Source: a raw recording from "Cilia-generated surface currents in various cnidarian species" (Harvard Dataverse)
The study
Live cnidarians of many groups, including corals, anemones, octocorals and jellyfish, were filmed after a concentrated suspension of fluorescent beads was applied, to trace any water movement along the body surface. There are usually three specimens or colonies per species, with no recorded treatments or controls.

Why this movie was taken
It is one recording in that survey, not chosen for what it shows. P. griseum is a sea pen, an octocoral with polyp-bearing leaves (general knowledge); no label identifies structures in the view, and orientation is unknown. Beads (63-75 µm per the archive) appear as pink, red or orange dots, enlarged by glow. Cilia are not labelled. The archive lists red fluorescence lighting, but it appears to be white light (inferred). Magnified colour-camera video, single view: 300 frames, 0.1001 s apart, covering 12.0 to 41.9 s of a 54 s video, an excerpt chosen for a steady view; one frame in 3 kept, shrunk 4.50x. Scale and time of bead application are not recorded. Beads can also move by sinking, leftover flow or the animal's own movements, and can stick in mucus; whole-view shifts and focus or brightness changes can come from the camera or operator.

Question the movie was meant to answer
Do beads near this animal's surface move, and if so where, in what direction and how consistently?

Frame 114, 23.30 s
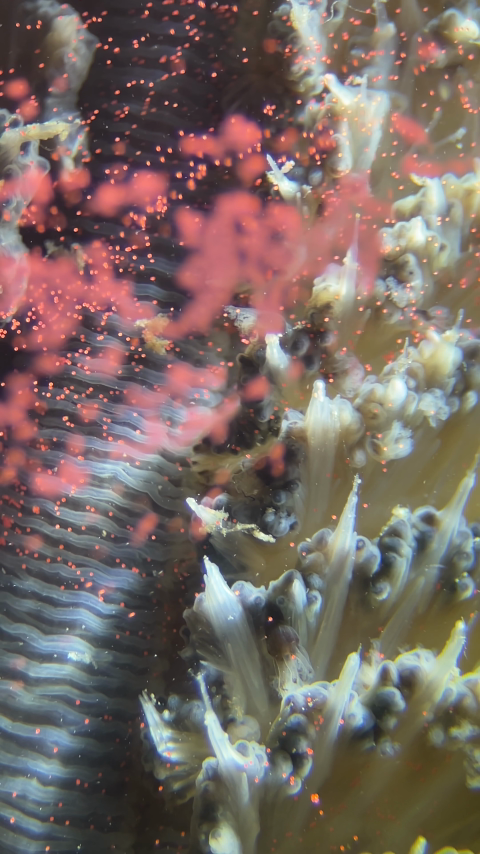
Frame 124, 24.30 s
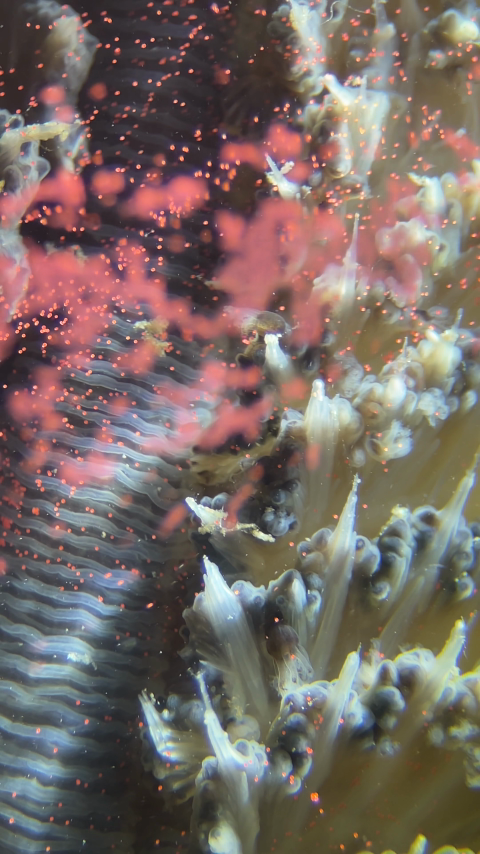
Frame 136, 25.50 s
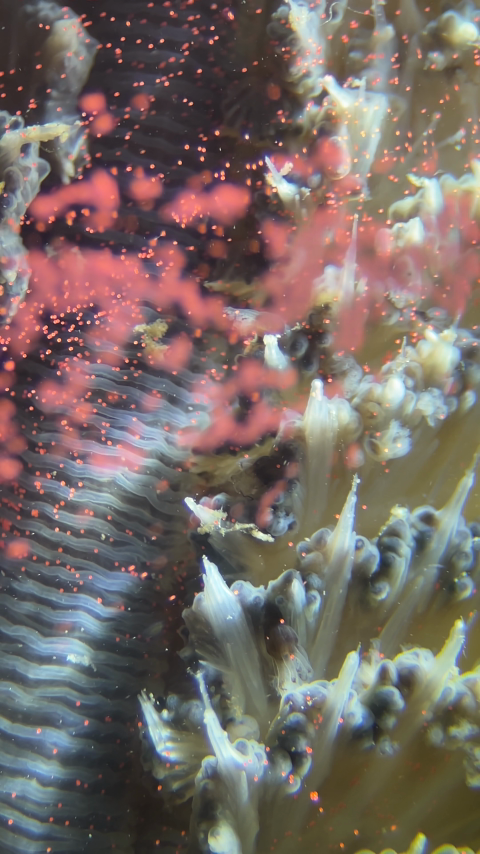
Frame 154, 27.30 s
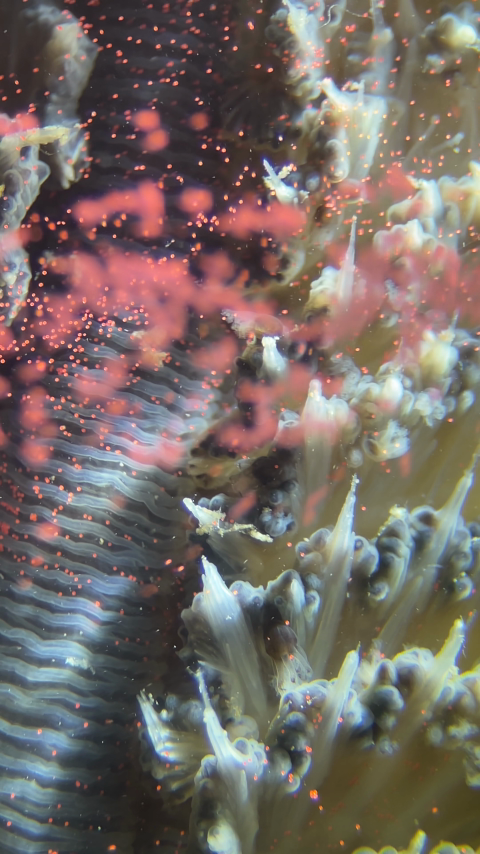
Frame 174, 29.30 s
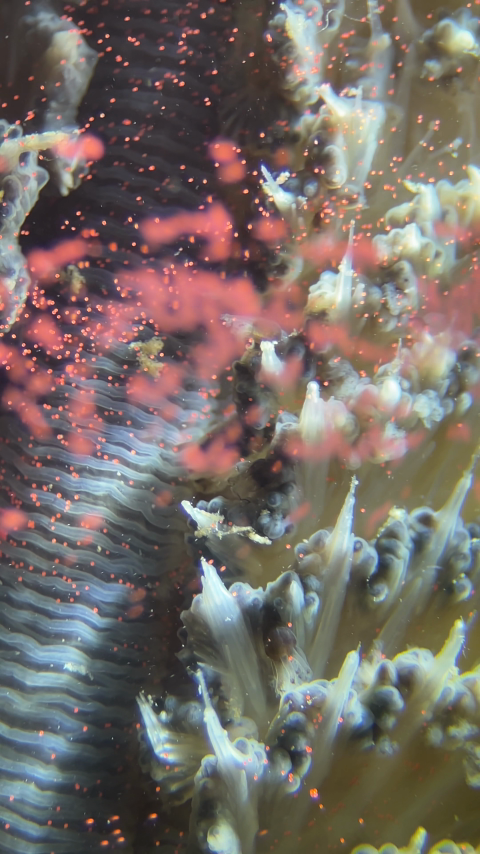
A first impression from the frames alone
Yellow-rimmed lobes enter from the lower end while the upper colony moves down toward them. Seen: a row of yellow-rimmed lobes, barely present at the edge at first, comes further into view from about 23 s and is plain at about 29-38 s. Over the same time the upper leaves and wall shift toward the lower leaves, and the tissue around the held bead hardly moves. The notes do not mention these lobes. Inference: if they really move toward the held bead, tissue converges on a near-fixed zone from both ends. Real shortening would do that, and so would a slight loss of magnification, but a simple camera slide would not. A local swelling of those lobes could also bring them into view.

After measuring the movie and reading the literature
A filmed sea pen shortens along its stem
In the camera's view this sea pen slowly shortened along its stem, drawing leaves together from both ends; of the three specimens filmed, two shortened and one lengthened, and what caused this was not tested.

A sea pen is a colony on a fleshy stem, the rachis, with polyp-bearing leaves at its sides. Two tests are missing and limit everything below. There is one view, so true shortening cannot be fully separated from bending toward the lens. There is no bead-free control, so the trigger is untested.

The observation holds, as one event in one movie. The lobed margin at lower right rises 24 px between frames 111 and 264 while the held bead moves 5 px; their vertical separation falls from 45 to 26 px and reaches 18 px at frame 300. The lobes do not swell, and they are already entering at frame 1, earlier than stated. Meanwhile the upper leaves descend up to 74 px, fading to a few pixels near the bottom.

The reader's convergence is real, but the reading needs narrowing. A change of scale fails: the field shrinks 10.6 % along the vertical and widens 3.7 % across, while the same kind of tracking on a synthetic zoom gives equal axes. At the same rows the wall compresses 17 %, the leaf bases 13 % and the outer leaf 5 %, with the wall's interval clear of both, and a flat tilt leaves 7.35 px of error. Kymographs show the wall's bands drawing together. I put true shortening, probably with some bending, at about 75 %. Muscle or water loss is inferred.

Several measurements do not help this reading. Band spacing by autocorrelation was inconclusive. I could not resolve whether leaves stay stiff while the gaps close, and regional widening spans zero. The graded strain from wall to leaf could come from bending. The compression axis lies 10-20° from the wall's ridge normal. No travelling wave was clear.

Of the two other specimens, specimen 3 shortens about 10 % and specimen 1 lengthens about 8 %, each roughly along its ridge normal. Ridge orientation is weakly defined in both, and these strains come mainly from leaves. So 2 of 3 specimens shorten and 1 lengthens, which speaks against a fixed response to beads.

The yellow rim is probably lens fringing, and the bead reverses late, so no anchor is shown. Frame skipping or shrinking is unlikely to have made the result; projection could have made part.

The passages read in the source paper do not report this. Contraction is known in Pennatula. What is left as new is a measurement of apparent strain in three Pteroeides recordings: ordinary behaviour, and a warning to subtract tissue motion before interpreting bead motion.

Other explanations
1. Loss of magnification: about 1 % as main cause. It needs equal shrinkage on both axes; the field shrinks 10.6 % on one and widens 3.7 % on the other.
2. Camera or dish slide: under 1 %. Shifts run from 74 px down to 3 px and the lobes go the opposite way.
3. Tilt or bending, in or out of the image plane: about 20 % as main cause, plausible as a contributor. For: strain is nearly uniaxial and graded from wall to outer leaf; texture sharpness rises in the lowest leaf (1.0 to 1.25) and falls in the upper leaf (1.0 to 0.82), as a depth change could give, though overlying beads confound the upper value. Against: a flat tilt (homography) leaves 7.35 px. A curved bend is not excluded.
4. Lobe swelling: not supported; hump spacing constant.
5. Yellow rim as tissue colour: probably instead lens fringing, as yellow-fringed margins also lie at lower right in 2 of 2 other movies.
6. Tracking of drifting beads instead of tissue: about 2 %; high NCC, robust fits, and landmarks agree by eye.

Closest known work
Nearest: PMC6567336 (opened, passages). Living Pennatula rubra colonies hold variable seawater 'driving their contraction and considerably changing their size', with withdrawal as a defence, citing Chimienti et al. 2018 (not opened). Same: a sea pen colony contracts. Differs: other genus, no frame-by-frame strain.
PMC13245900 (opened, passages): in Pennatula phosphorea mechanical stimulation elicits light waves often coupled with muscular contraction. Differs: other genus, stimulus known, no strain map.
PMC13111671 (opened, passages): the source study of these recordings; length change not measured.
LEFT AS NEW: only the measured apparent strain in three Pteroeides griseum recordings. Searches found no such measurement, but they cover only titles and abstracts in PMC.

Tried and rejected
Ridge spacing by autocorrelation: weak peaks, inconclusive. Within-leaf versus between-leaf strain: unresolved, wide intervals. Regional widening: every du/dx interval spans zero, so the +3.7 % is a whole-field figure only. Focus index: confounded by beads. Travelling wave: none clear in local strain rates. Lobe positions before about frame 81: clipped by the edge, not used. Bead as anchor: it reverses late. Rachis strain in the other specimens: too few wall tracks, 2 and 14.
RAW DATA HANDLING: frames are 1 in 3 and shrunk 4.5x. No frozen or spliced frames were evident: frame differences ranged only 2.8-6.6, and tracks are smooth, so decimation or downscaling is unlikely to create a 74 px graded shift. Projection of a 3-D animal into one view could produce part of it. The excerpt was chosen for a steady view and ends while shortening is still accelerating, so the full extent and any recovery are unseen.

